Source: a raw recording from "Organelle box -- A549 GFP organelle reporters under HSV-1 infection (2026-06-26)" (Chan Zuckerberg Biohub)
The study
Live A549 human lung adenocarcinoma cells, each well carrying one GFP-tagged organelle marker, are left uninfected or given mCherry-tagged herpes simplex virus 1 (HSV-1) at MOI 3, and filmed by spinning-disk confocal.

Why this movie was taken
It is one of 32 infected fields (wells B4, C4) with GFP-tagged ACTB, an actin cytoskeleton marker; 9 uninfected fields (well A4) are the control. It was not chosen for what it shows and may be uneventful. Four panels show one field in well B4: top left, GFP-ACTB; top right, label-free phase; bottom left, the virus's mCherry, which fills infected cells; bottom right, Hoechst (DNA). Seven frames, at 0, 3, 6, 9, 12, 15 and 18 h after virus was added; 0.352 µm per pixel. GFP is a maximum projection that may not span the cells' whole depth; the other panels are single planes. Fluorescence is reduced in size, with gamma 0.7 and fixed contrast; the brightest parts can saturate. Bleaching, drift and focus are uncorrected. Cells can move, divide or detach unseen between frames. Fields of one well may overlap and are not independent replicates.

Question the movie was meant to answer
What, if anything, changes in the actin reporter, cell shape, nuclei and viral signal over 18 h after virus is added, compared with uninfected cells?

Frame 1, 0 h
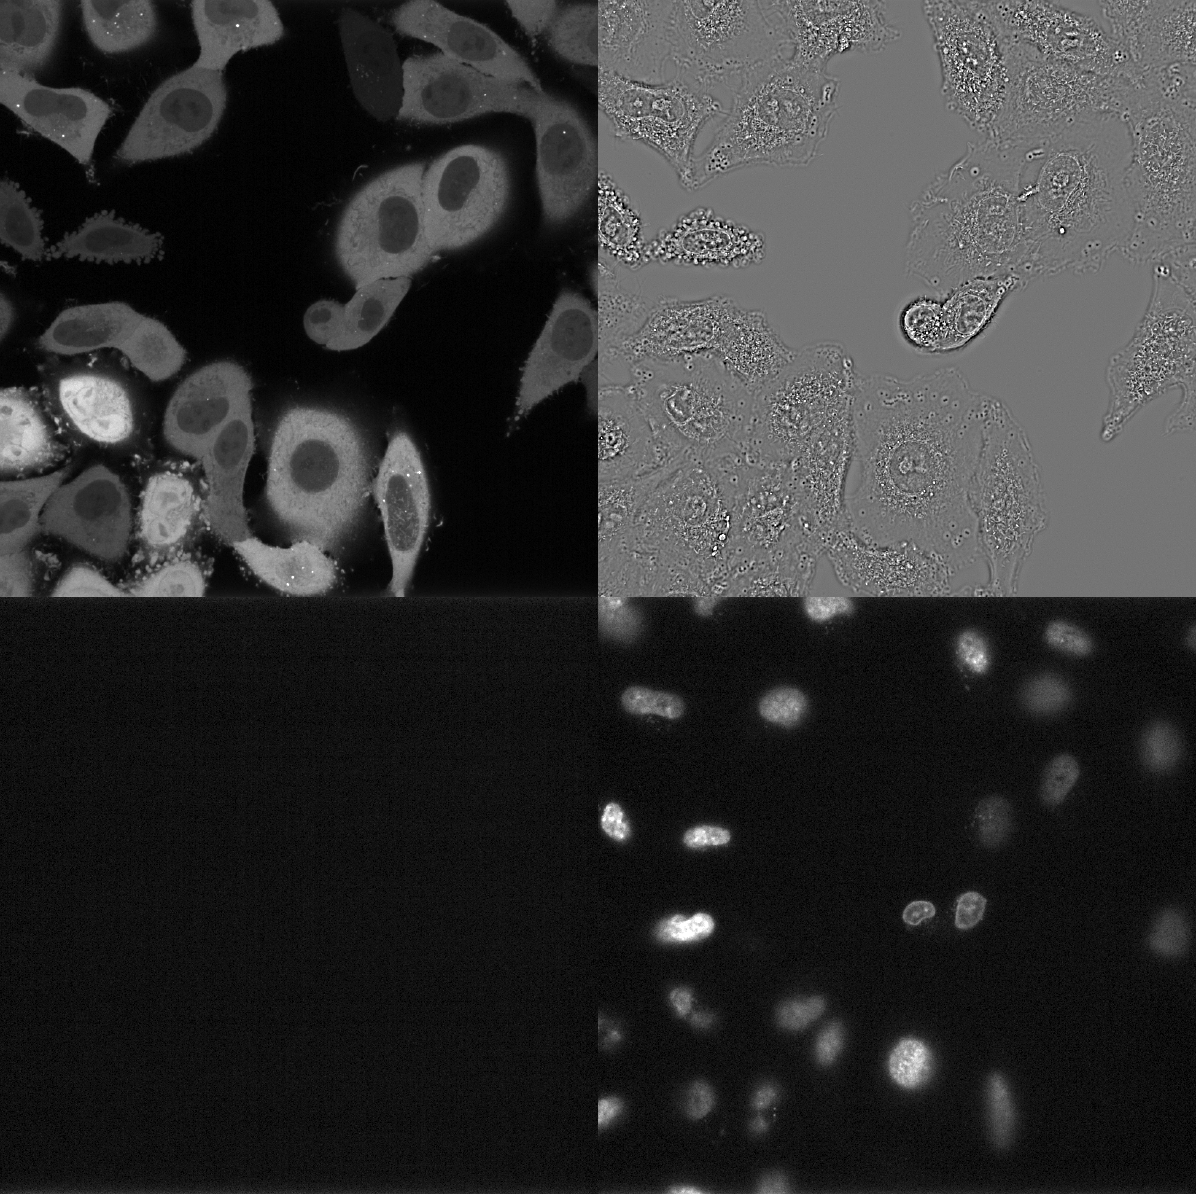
These A549 lung epithelial cells carry GFP-tagged β-actin, which cells cycle between soluble monomers and the filaments of cortex, protrusions and stress fibres that set shape and adhesion. HSV-1 enters at the plasma membrane, and its capsids travel to the nucleus, where viral genes are transcribed, DNA is replicated and new capsids assemble. The experiment asks whether actin organisation, cell shape and nuclei change as infection proceeds.

No cell yet shows viral mCherry, as expected before viral genes have had time to be expressed. Most GFP-ACTB is diffuse in the cytoplasm and weaker in nuclei, with scattered puncta and no obvious stress fibres. That suggests a large soluble pool, but the cells' thin spread margins, clear in phase, are mostly missing from the GFP image, so basal filaments may lie outside the sampled depth.

The population is already uneven. Several crowded cells have very strong GFP across the cell body, internal voids, lobed or fragmented-looking DNA and surrounding blebs or protrusions; two cells nearby have knobbly edges. A small paired cell has two compact nuclei with DNA staining strongest at the rim, perhaps a recent division or stress. These features precede detectable viral expression, so they cannot later be credited to infection by default.

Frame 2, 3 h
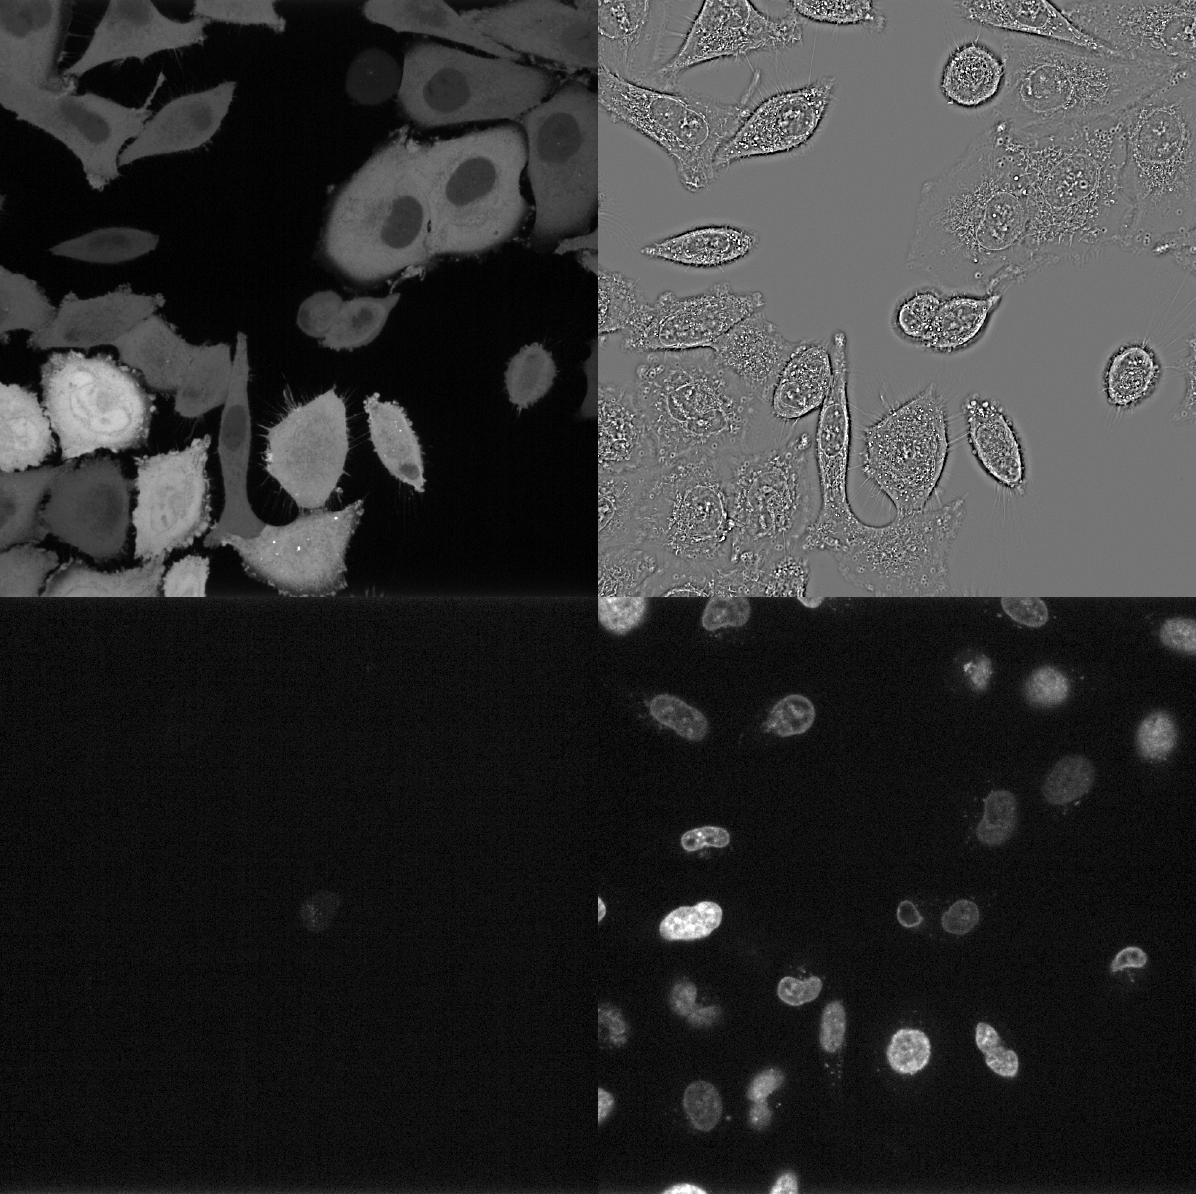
Some cells have pulled in their margins while neighbours stay spread, so shape change is beginning cell by cell, before most cells have detectable virus. Phase confirms that a broad cell, its slender neighbour and one farther right have become compact. Fine straight processes at their edges, GFP-ACTB-positive in the first two, are probably retraction fibres left where adhesions held as actomyosin contracted. A dim-GFP cell has rounded. In three uninfected fields cells stay flat over this interval and occupy more area, rounding mainly to divide, so ordinary motility is an unlikely explanation. Early infection is the likelier one, although the wells differ and no causal step is visible. One knobbly cell is now a smooth spindle, so that edge state was reversible.

As cells contract, many lose the GFP-poor nucleus: the median nuclear-to-cytoplasmic GFP-ACTB ratio rises from about 0.56 to 0.85. Cytoplasm stacking over the nucleus in thicker cells probably explains most of this.

The first faint mCherry is in the smaller cell of the pair, suggesting early viral expression, although its rim-weighted DNA preceded this. More nuclei now show rims, but Hoechst is also sharper, so chromatin displacement is uncertain.

The strongly GFP-positive cells now fill out toward their phase outlines, so the "blebs" noted at 0 h were probably partly sampled spread margins.

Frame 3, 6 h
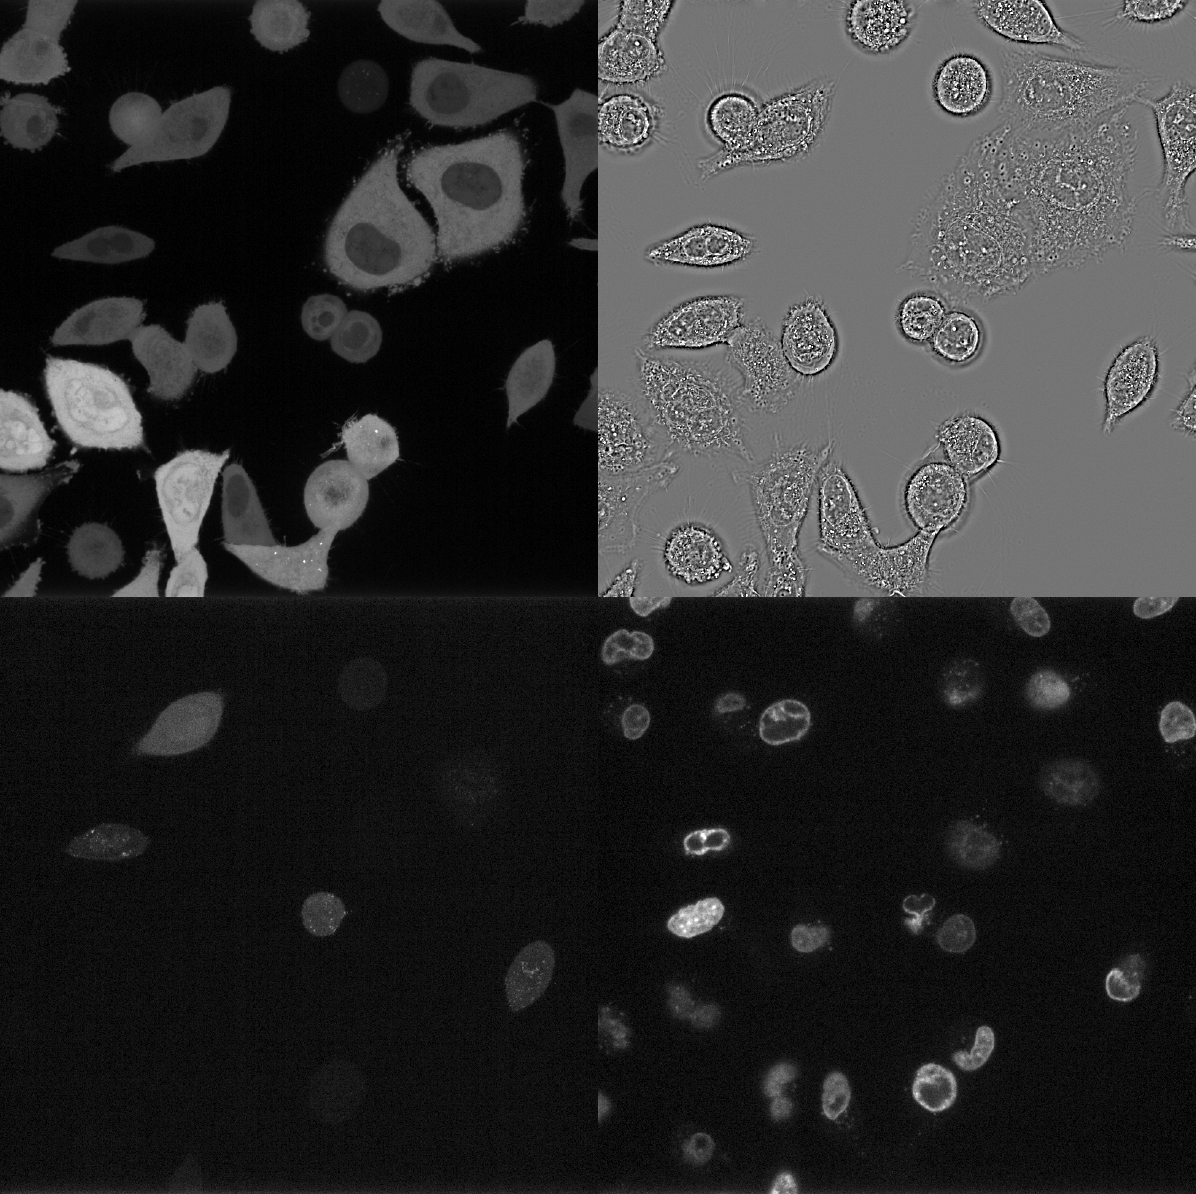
Infection is now established in part of the population, and nuclei are changing with it. Viral mCherry is clear in four cells and faint in about four more. In the clear four, Hoechst outlines nuclear rims around dark interiors. The broad cell with retraction fibres at 3 h went from speckled DNA to a rim as faint mCherry appeared. An mCherry-negative nucleus stays bright and speckled, so focus alone is unlikely to explain this. Growing viral replication compartments are probably displacing host chromatin, as known for HSV-1 (PMC6832731). Three clear positives had rims or holes at 3 h, before detectable mCherry, so I now take some of those rims as early infection; the small paired cell's 0 h rim still needs another cause.

More cells detach their margins and round, including that broad cell and its slender neighbour, confirmed in phase. The area covered by GFP-ACTB falls from about 48% to 33% of the field in these three hours, whereas in uninfected fields it grows. Rounding does not track mCherry: some round cells lack it, while three clear positives remain elongated. GFP-ACTB stays mostly diffuse. The large pair looks separated in GFP, but phase still shows continuous spread cytoplasm.

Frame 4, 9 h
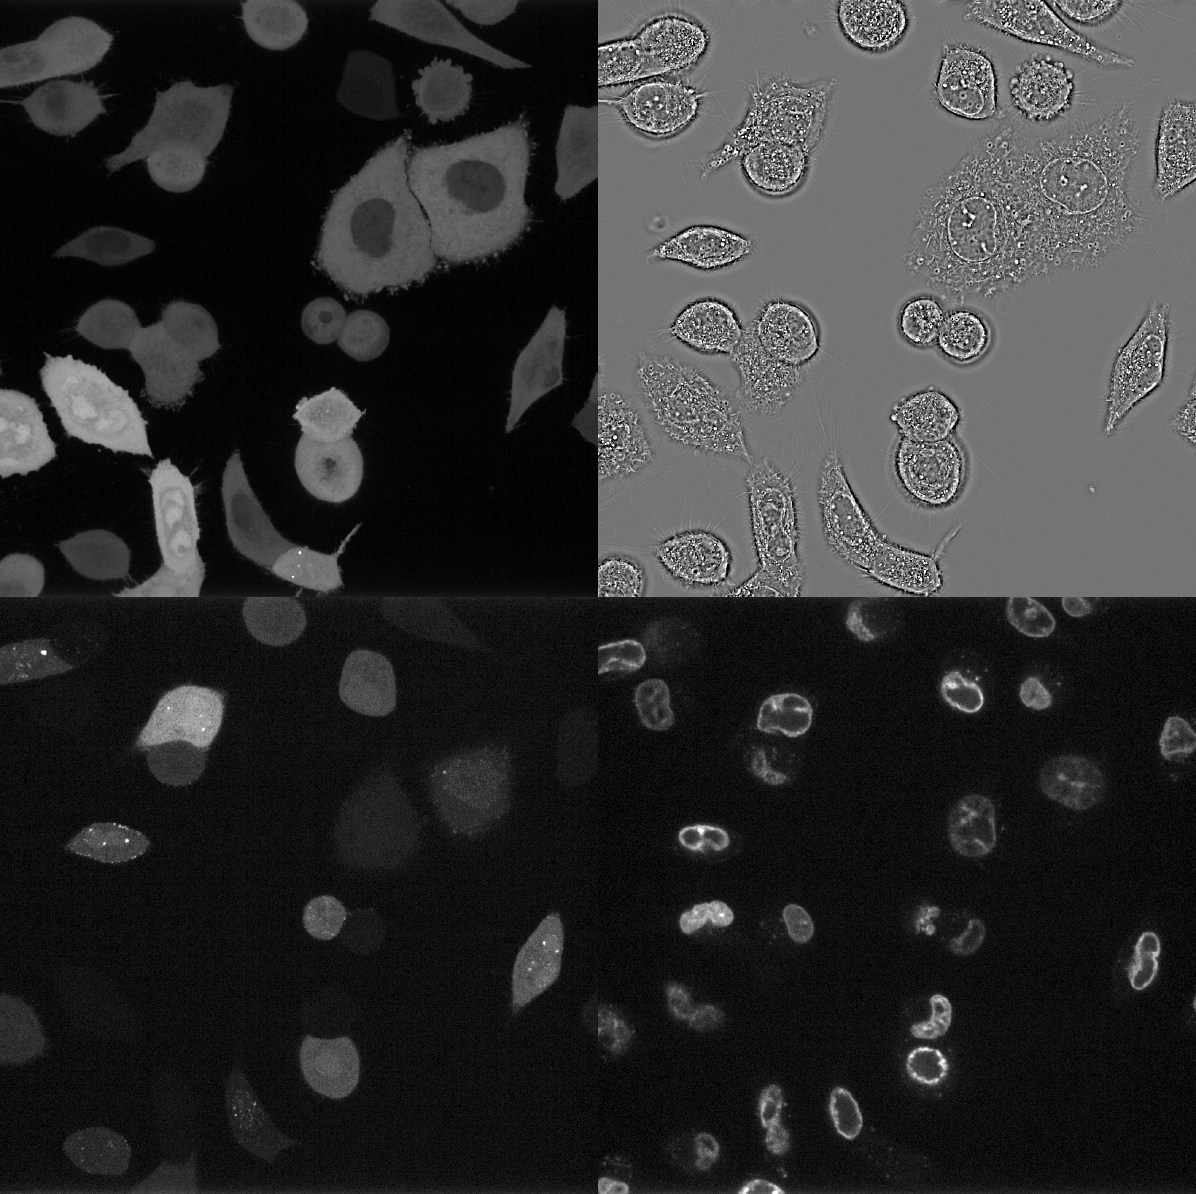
Viral expression now spreads through most of the population, with late starters trailing the first by hours. The earliest positives have brightened, and cells that were blank or barely positive at 6 h, including both of the large flat pair, now carry mCherry. This could be uneven entry and expression timing or some secondary spread. Several strong positives contain bright puncta, possibly concentrated viral product; their identity is unclear.

More positive nuclei have marginal chromatin, consistent with expanding replication compartments. The bright, lobed nucleus without detectable mCherry still lacks a clear rim.

Rounding is not a one-way infection effect: the dim-GFP cell and another round cell regain angular or tapered margins as mCherry rises, while an mCherry-negative spread cell becomes round and knobbly. One cell loses contact with its round neighbour, leaving a thin process.

In the strongest GFP-ACTB cells, brighter internal patches roughly overlap DNA lobes, suggesting nuclear actin or overlying cytoplasm. No stress fibres emerge.

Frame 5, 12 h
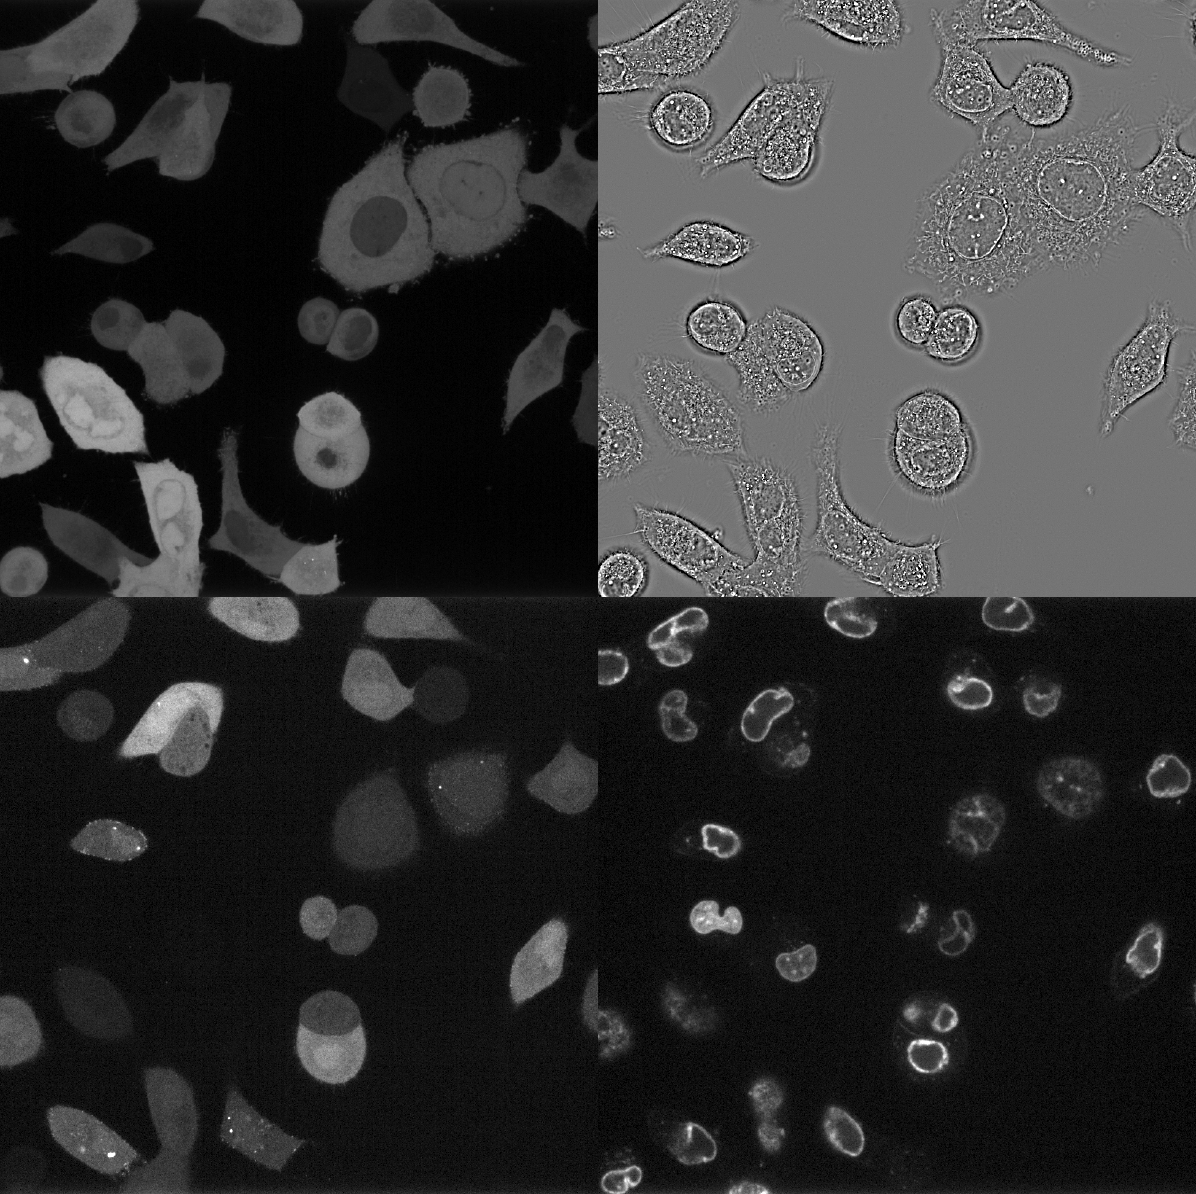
Viral expression now reaches almost every cell, while cells still differ in timing. Previously blank or barely positive cells, including strong GFP-ACTB cells and the former knobbly one, now carry mCherry. The three-cell cluster has no clear mCherry, including the cell with the bright, lobed nucleus, so these cells are late or uninfected. The right-hand spindle loses its distinct puncta as its signal becomes diffuse, so puncta are not simply accumulating.

Infection still does not commit cells to rounding. The round cell at the top edge flattens as mCherry rises and its chromatin becomes rimmed, and the lower-left positive lengthens, while an upper-left cell that bore fine processes at 9 h rounds up. Tightly apposed partners keep sharply different mCherry levels, arguing against fusion.

Actin enters one nucleus. In one large flat cell, nuclear GFP-ACTB nearly doubles since 9 h while the cytoplasm dims, taking their ratio from about 0.4 to 1.0; its neighbour's nucleus stays dark. The cell has not rounded and the nuclear outline persists as a thin dark line, so altered envelope permeability is more likely than cytoplasm lying over the nucleus. In the strongest expressers, GFP patches sit within nuclear outlines, favouring nuclear actin over overlying cytoplasm, but they preceded clear mCherry, and a strong expresser in an uninfected field also has a GFP-filled nucleus.

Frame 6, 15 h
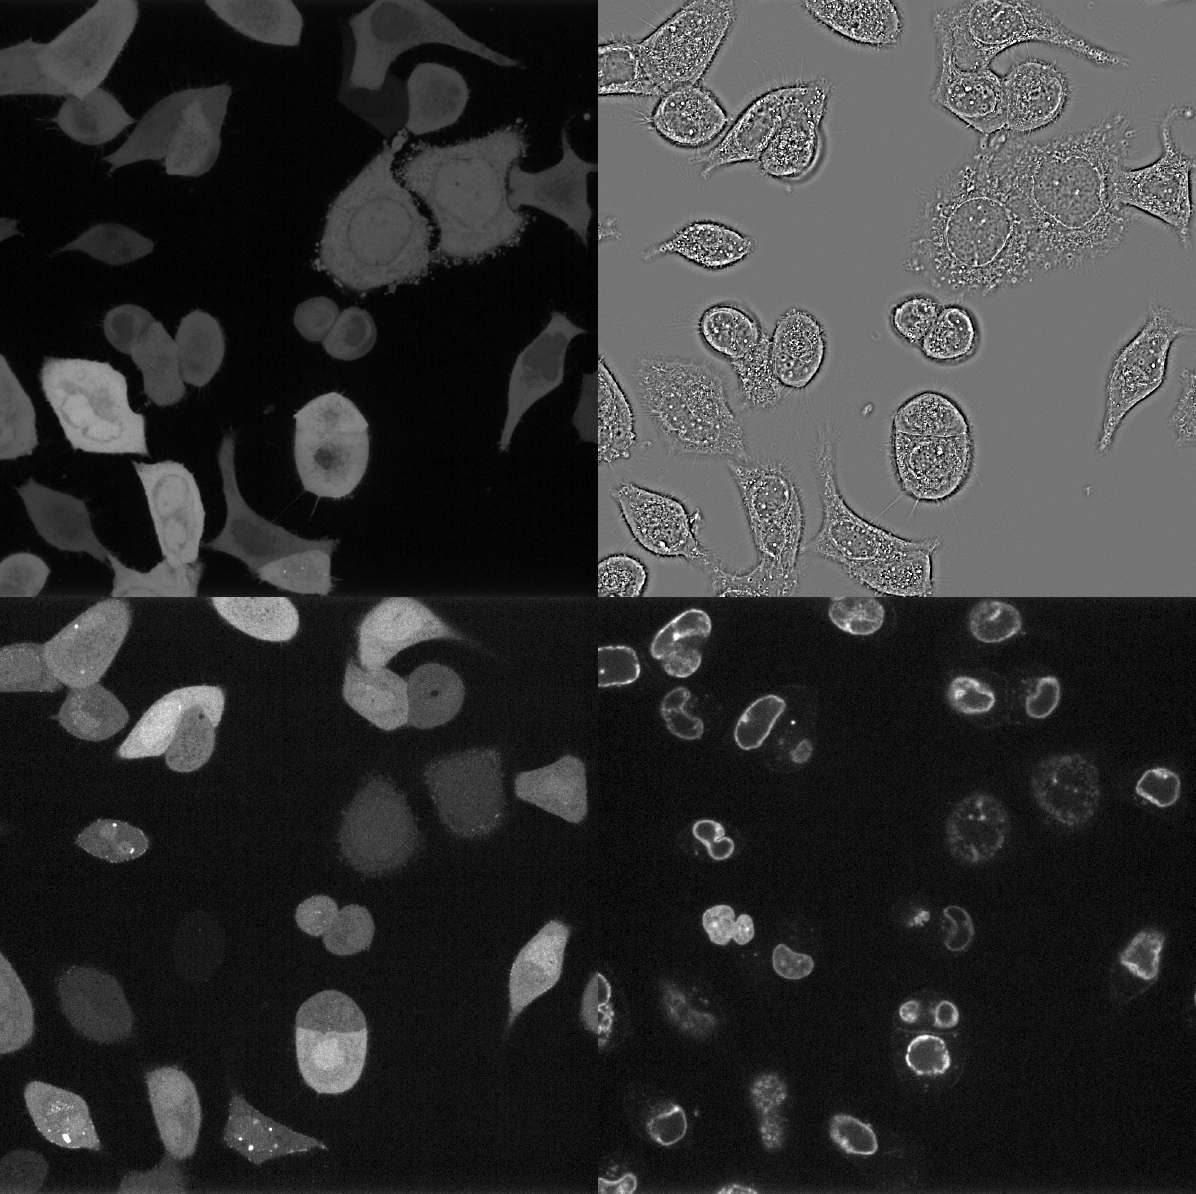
Viral expression is still rising, and the actin change in the large flat pair has spread to both cells. At 12 h one nucleus excluded GFP-ACTB; now its nuclear signal has risen about 1.7-fold and matches its cytoplasm, which has dimmed and fragmented into beads at its edges. Phase still shows broad spread cytoplasm, and the nuclei have swollen, the first-changed one to about 1.5 times its 9 h area. A rise inside a swelling nucleus in a cell that stays flat fits actin entering through a leaky envelope better than overlying cytoplasm. HSV-1 is known to dilate nuclear pores and impair the envelope (PMC6584977), but whether that happens here is not shown. This is not simply advanced infection: mCherry in the pair stays low and has stopped rising in the first-changed cell, while the brighter lower cell of the stacked pair keeps a GFP-poor nuclear region, where mCherry has been enriched inside the chromatin rim since 9–12 h.

The late cluster is no longer wholly negative: its separating right cell shows very faint mCherry, but the lobed-nucleus cell remains blank.

Two round cells broaden against neighbours as mCherry rises, again separating rounding from infection. At the left edge a much dimmer GFP-ACTB cell with sharply rimmed nuclear pieces occupies the place of the strong expresser, which had speckled DNA and bright nuclear GFP; it may be a different cell, so this is not evidence of GFP loss. The other strong expressers dim only slightly.

